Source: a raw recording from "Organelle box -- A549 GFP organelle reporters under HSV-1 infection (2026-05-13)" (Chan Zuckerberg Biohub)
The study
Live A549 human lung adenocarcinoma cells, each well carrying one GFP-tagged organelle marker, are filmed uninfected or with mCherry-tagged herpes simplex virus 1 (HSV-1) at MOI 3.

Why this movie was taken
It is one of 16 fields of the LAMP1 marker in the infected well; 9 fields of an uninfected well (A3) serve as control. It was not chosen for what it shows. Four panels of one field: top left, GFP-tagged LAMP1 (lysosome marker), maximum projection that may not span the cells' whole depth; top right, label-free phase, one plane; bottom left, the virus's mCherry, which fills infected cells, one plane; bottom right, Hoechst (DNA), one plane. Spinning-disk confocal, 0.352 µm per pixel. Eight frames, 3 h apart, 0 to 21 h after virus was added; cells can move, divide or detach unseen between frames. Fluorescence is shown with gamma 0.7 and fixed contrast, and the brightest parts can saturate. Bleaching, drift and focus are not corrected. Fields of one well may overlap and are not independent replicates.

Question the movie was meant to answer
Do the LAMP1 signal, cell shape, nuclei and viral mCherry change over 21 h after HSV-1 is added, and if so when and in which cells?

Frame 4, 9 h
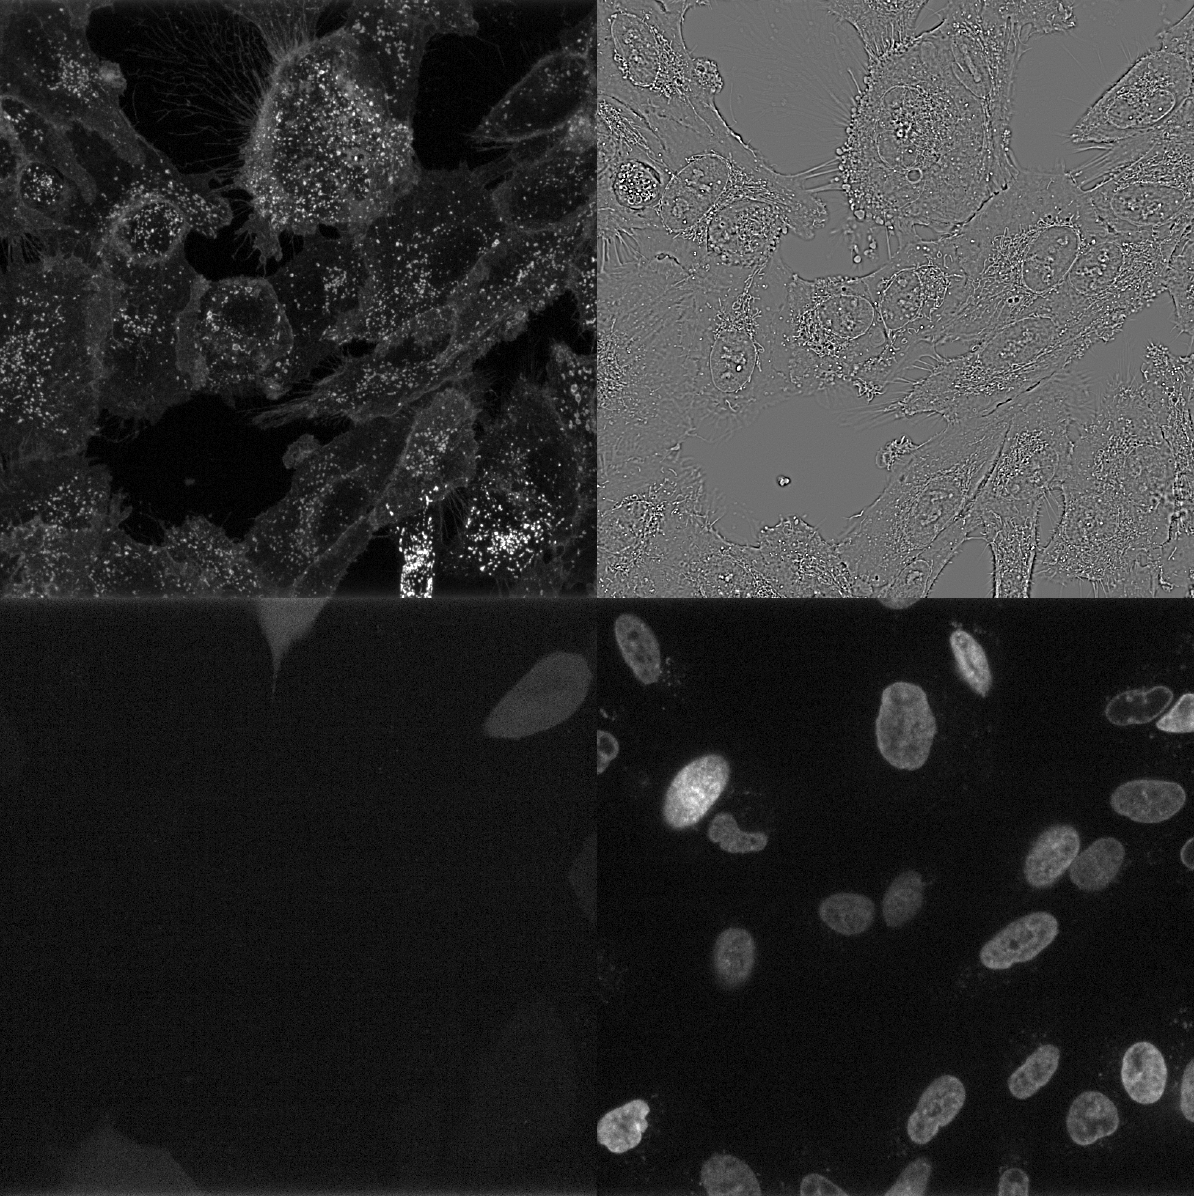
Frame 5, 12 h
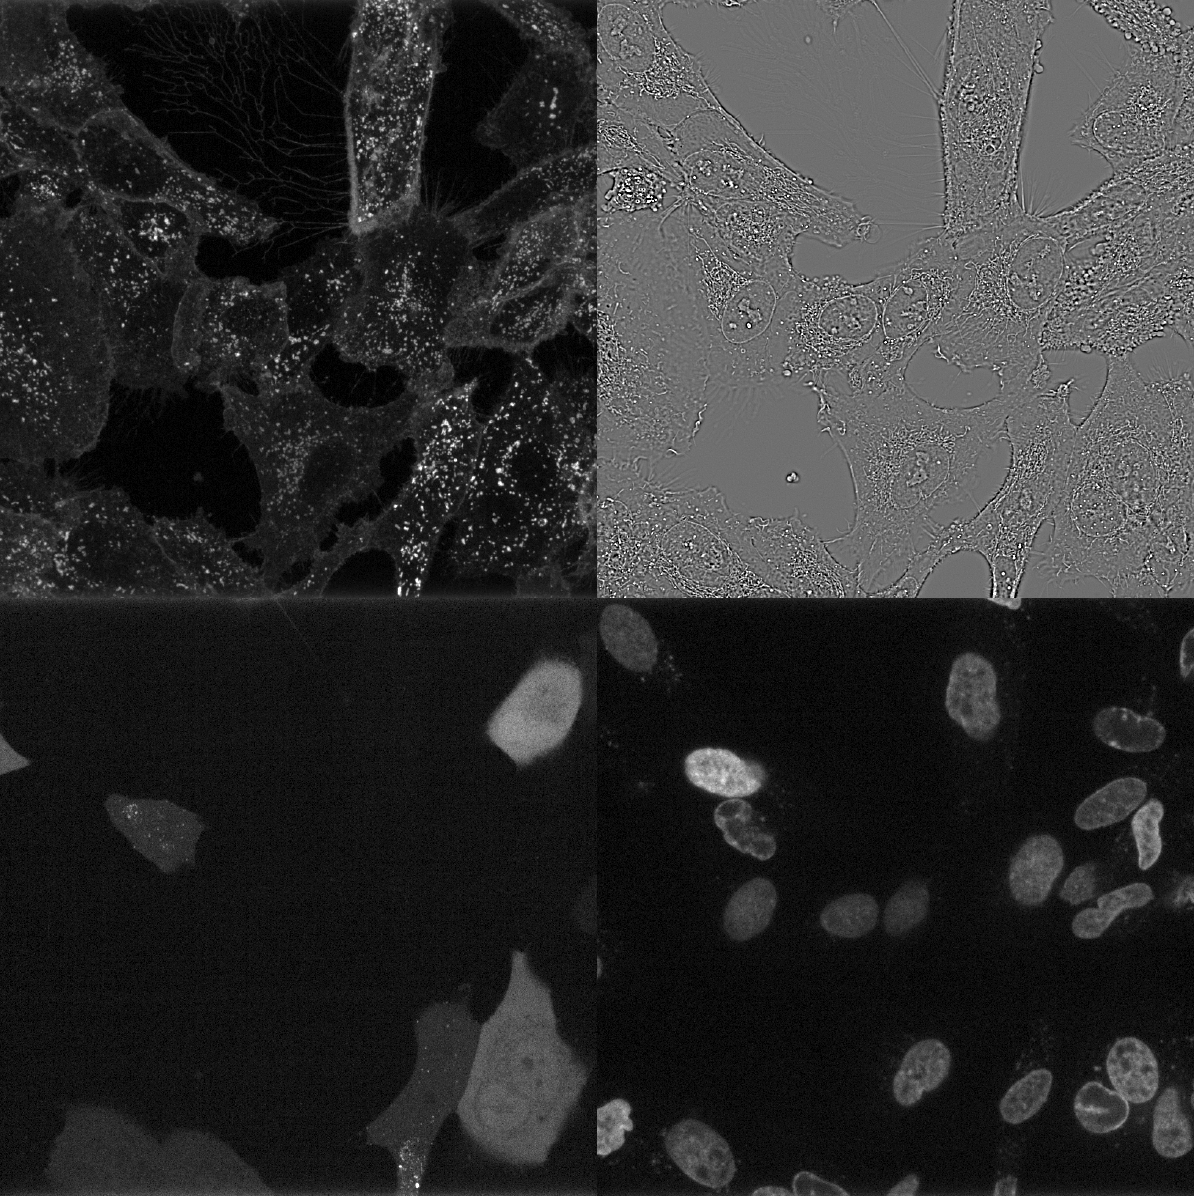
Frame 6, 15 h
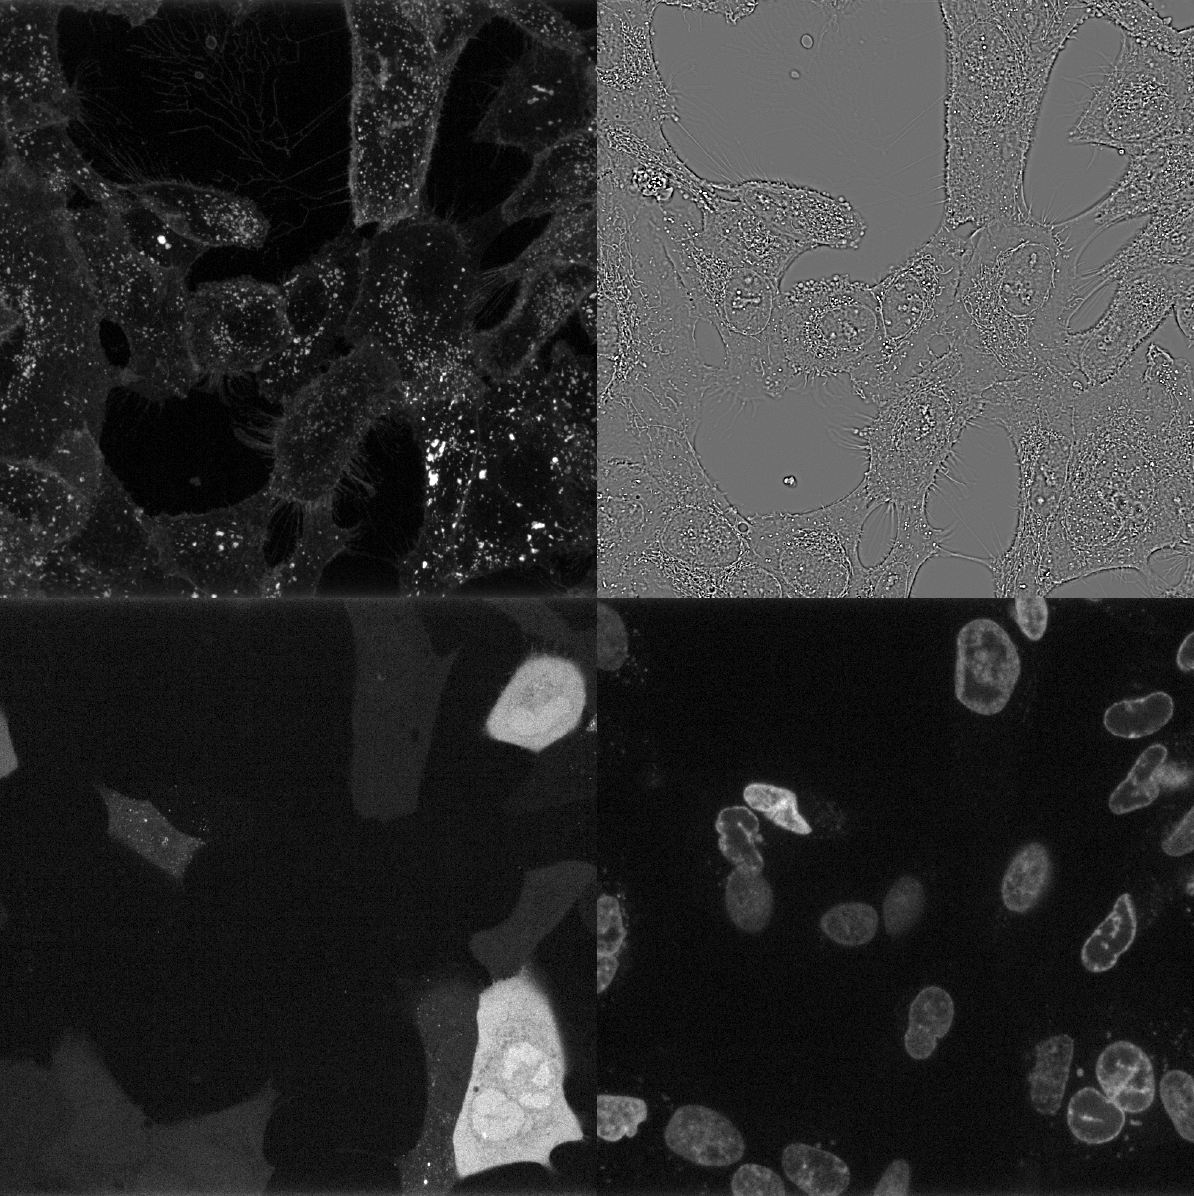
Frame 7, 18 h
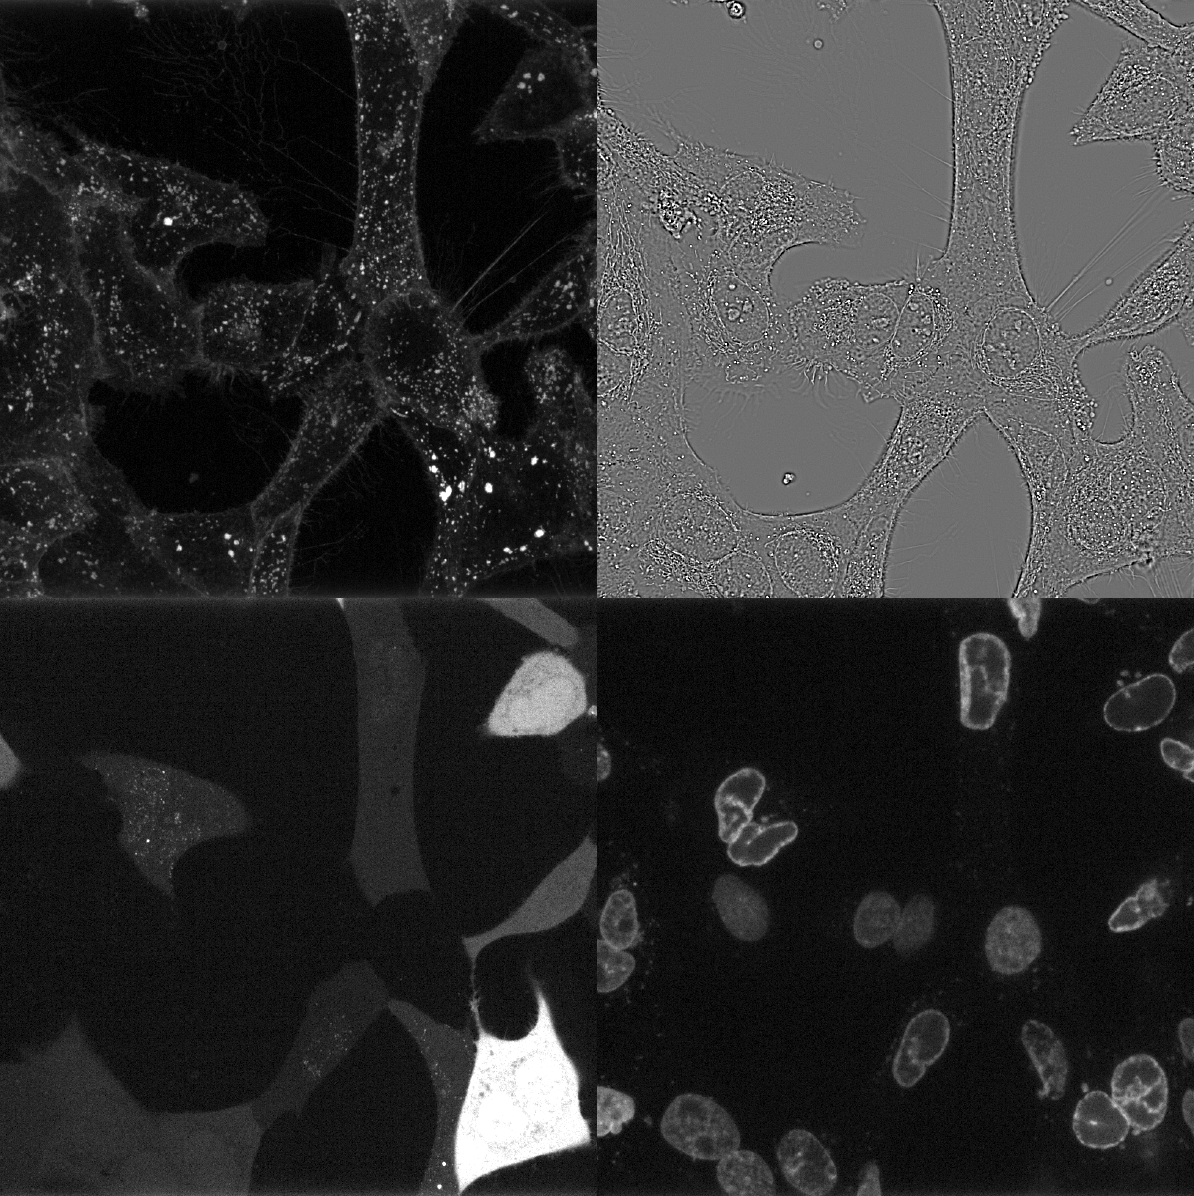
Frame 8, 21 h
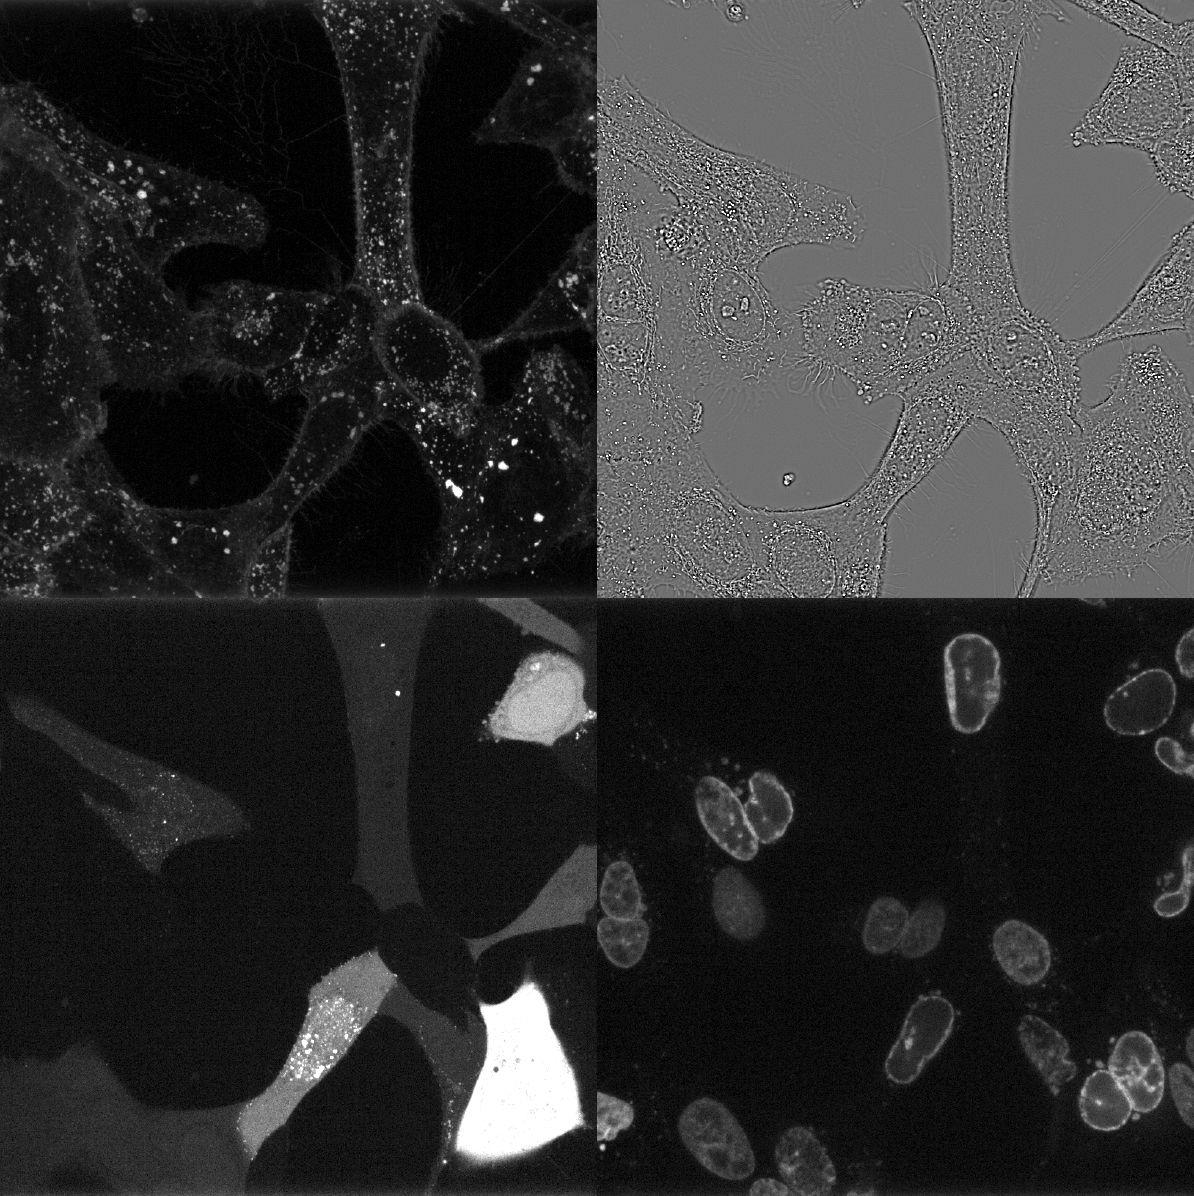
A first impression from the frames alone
A long-stable Hoechst-bright nucleus marginates within 3 h as its border with an infected neighbour disappears. The frames show the nucleus bright and textured from 0 to 15 h. At 15 h it is angular and abuts an already hollow nucleus, with a LAMP1-lined border and a sharp mCherry edge between the cells. At 18 h two hollow nuclei lie there under continuous mCherry, and neither border is visible. Some HSV-1 strains are known to fuse cells. Inference: fusion may have exposed a late or unproductive nucleus to a cytoplasm already rich in viral proteins, so that it skipped the usual slow onset. The angular shape at 15 h could mark the moment of contact or squeezing. Independent infection that happened to mature in the same interval is the main alternative, and identity across the 3 h gap is probable rather than certain.

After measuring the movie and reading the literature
Two herpes-infected cells probably merge; nucleus hollows
In one pair of cells filmed 15 to 18 hours after herpes simplex virus was added, the border between them disappeared, the viral red protein came to fill both, and a bright nucleus turned hollow; that cell was already faintly red beforehand, and three unmerged nuclei hollowed within 3 hours too.

HSV-1 replication pushes host chromatin to the nuclear edge, so Hoechst-stained nuclei turn hollow. The first reader saw a bright nucleus do this within 3 h as the border with an infected neighbour vanished, and proposed that fusion had exposed a late nucleus to ready-made viral proteins.

What could not be tested comes first: there is no membrane marker, dye exchange or viral-protein stain, and frames are 3 h apart. One test came out against a simple fusion signature: donor mCherry fell here but rose in both repeats.

The event itself is seen, once. A textured bright nucleus and a lobed hollow one lie side by side at 15 h; at 18 h two hollow nuclei share one red outline. Hoechst totals and the lack of another candidate make it probable, not certain, that one is the formerly bright nucleus.

Fusion is inferred, at about 70%. The mCherry step disappears, and donor mCherry falls to 0.69 of its value as the red area grows 2.4-fold; none of 19 other matched segments at that interval fell as far. B_3_3 has a similar event: a one-nucleus red cell and a two-nucleus unlabelled neighbour at 18 h become one red outline with three nuclei at 21 h. B_3_11 is only possible and B_3_14 negative. Against fusion, total mCherry rose 1.7-fold, adjoining red territories in B_3_11 reach similar levels with a line still visible, and an uninfected pair also loses its LAMP1 line.

Faster hollowing through fusion is not supported. At 15 h the bright cell already held faint mCherry over its footprint (+3.9, about zero at 12 h and in neighbours) and puncta, so it was infected or already leaking. Three of three unmerged nuclei measured passed the uninfected maximum within one 3 h step. In neither repeat did a joined nucleus hollow promptly. Hand-cut masks do give the main nucleus a larger change than those three. In B_3_3 a hollow nucleus sits in an mCherry-negative cell at 18 h, so absence of red does not mean absence of infection.

Image processing matters. The LAMP1 maximum projection can hide or create a border where cells overlap, and single-plane mCherry and Hoechst also change with cell thickness and focus; flattening could account for part of both falls. Saturation does not explain the 12-21 h Hoechst change.

HSV-1 fusion and margination are both known (nearest opened paper PMC5962101; also), and the archive has no paper. What remains is one probable live example in A549 cells, with one clear and one possible counterpart in the same well, whose fields may overlap. Cause is untested.

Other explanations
1. Recipient independently infected, then fusion: 50%. For: faint mCherry over its footprint, puncta and altered nuclear shape at 15 h. Against: the faint signal falls with distance from the donor (5.2, 4.3, 3.7, 1.8).
2. Recipient uninfected, early leak through a small pore at 15 h, then full fusion: 20%. For: that gradient. Against: a steep 55-to-22 step beside it; a diffusible protein should equalise quickly (inference).
3. No fusion; two infected cells overlap or match in level and the border is hidden by the projection: 25%. For: similar levels across a visible border in B_3_11, LAMP1 line loss in an uninfected pair, total mCherry up 1.7-fold. Against: the donor's fall, and no border seen in either channel for two frames.
4. Bright nucleus lost or replaced: 5%. Against: no other candidate nearby; the pair's Hoechst at 18 h (890) is nearly three times the lobed nucleus alone (313).
5. Haze, bleed-through or saturation causing the faint mCherry: rejected (absent in the same cell at 12 h with a brighter nucleus, absent at equal distances in other directions).

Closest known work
Nearest: PMC5962101 (passages opened). HSV-1 syncytia in Vero cells, fixed, scored by ZO-1 and DAPI; mutations in four viral genes, or salubrinal with wild-type virus, cause fusion. Same: infected cells merge. Differs: fixed cells, no before-and-after of a joined nucleus.
PMC12499918 (passages opened): syncytial HSV-1 glycoprotein variants with an EGFP reporter, nuclei per syncytium counted. Differs: no nuclear timing in the passages read.
PMC6832731 (passages opened): live Vero and B cells; chromatin margination accompanies growth of the replication compartment. Differs: no fusion.
PMC8472851 (passages opened): review of HSV-1 fusion proteins and syncytial mutations.
PMC5378911, PMC8673650 (abstracts only): HSV-1 chromatin margination.
Left as new: only a time-lapse example in A549 cells of a probable merger with the joined nucleus followed. My searches found no report of chromatin timing in nuclei joined to an HSV-1 syncytium; they covered open-access titles and abstracts only.

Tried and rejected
Haze, bleed-through and saturation do not explain the faint mCherry. Loss of the bright nucleus was tested by local census and Hoechst total. Watershed failed on the lobed nucleus, so hand-cut masks were added. Some a check masks are fragments (B_3_11 lobed at 12 h; B_3_3 donor at 15 and 18 h); the lobed nucleus was checked by eye in a check. A fall in mCherry as a general mark of fusion was rejected: it rose in both repeats. LAMP1 profiles in the repeats were inconclusive because puncta mask the border.

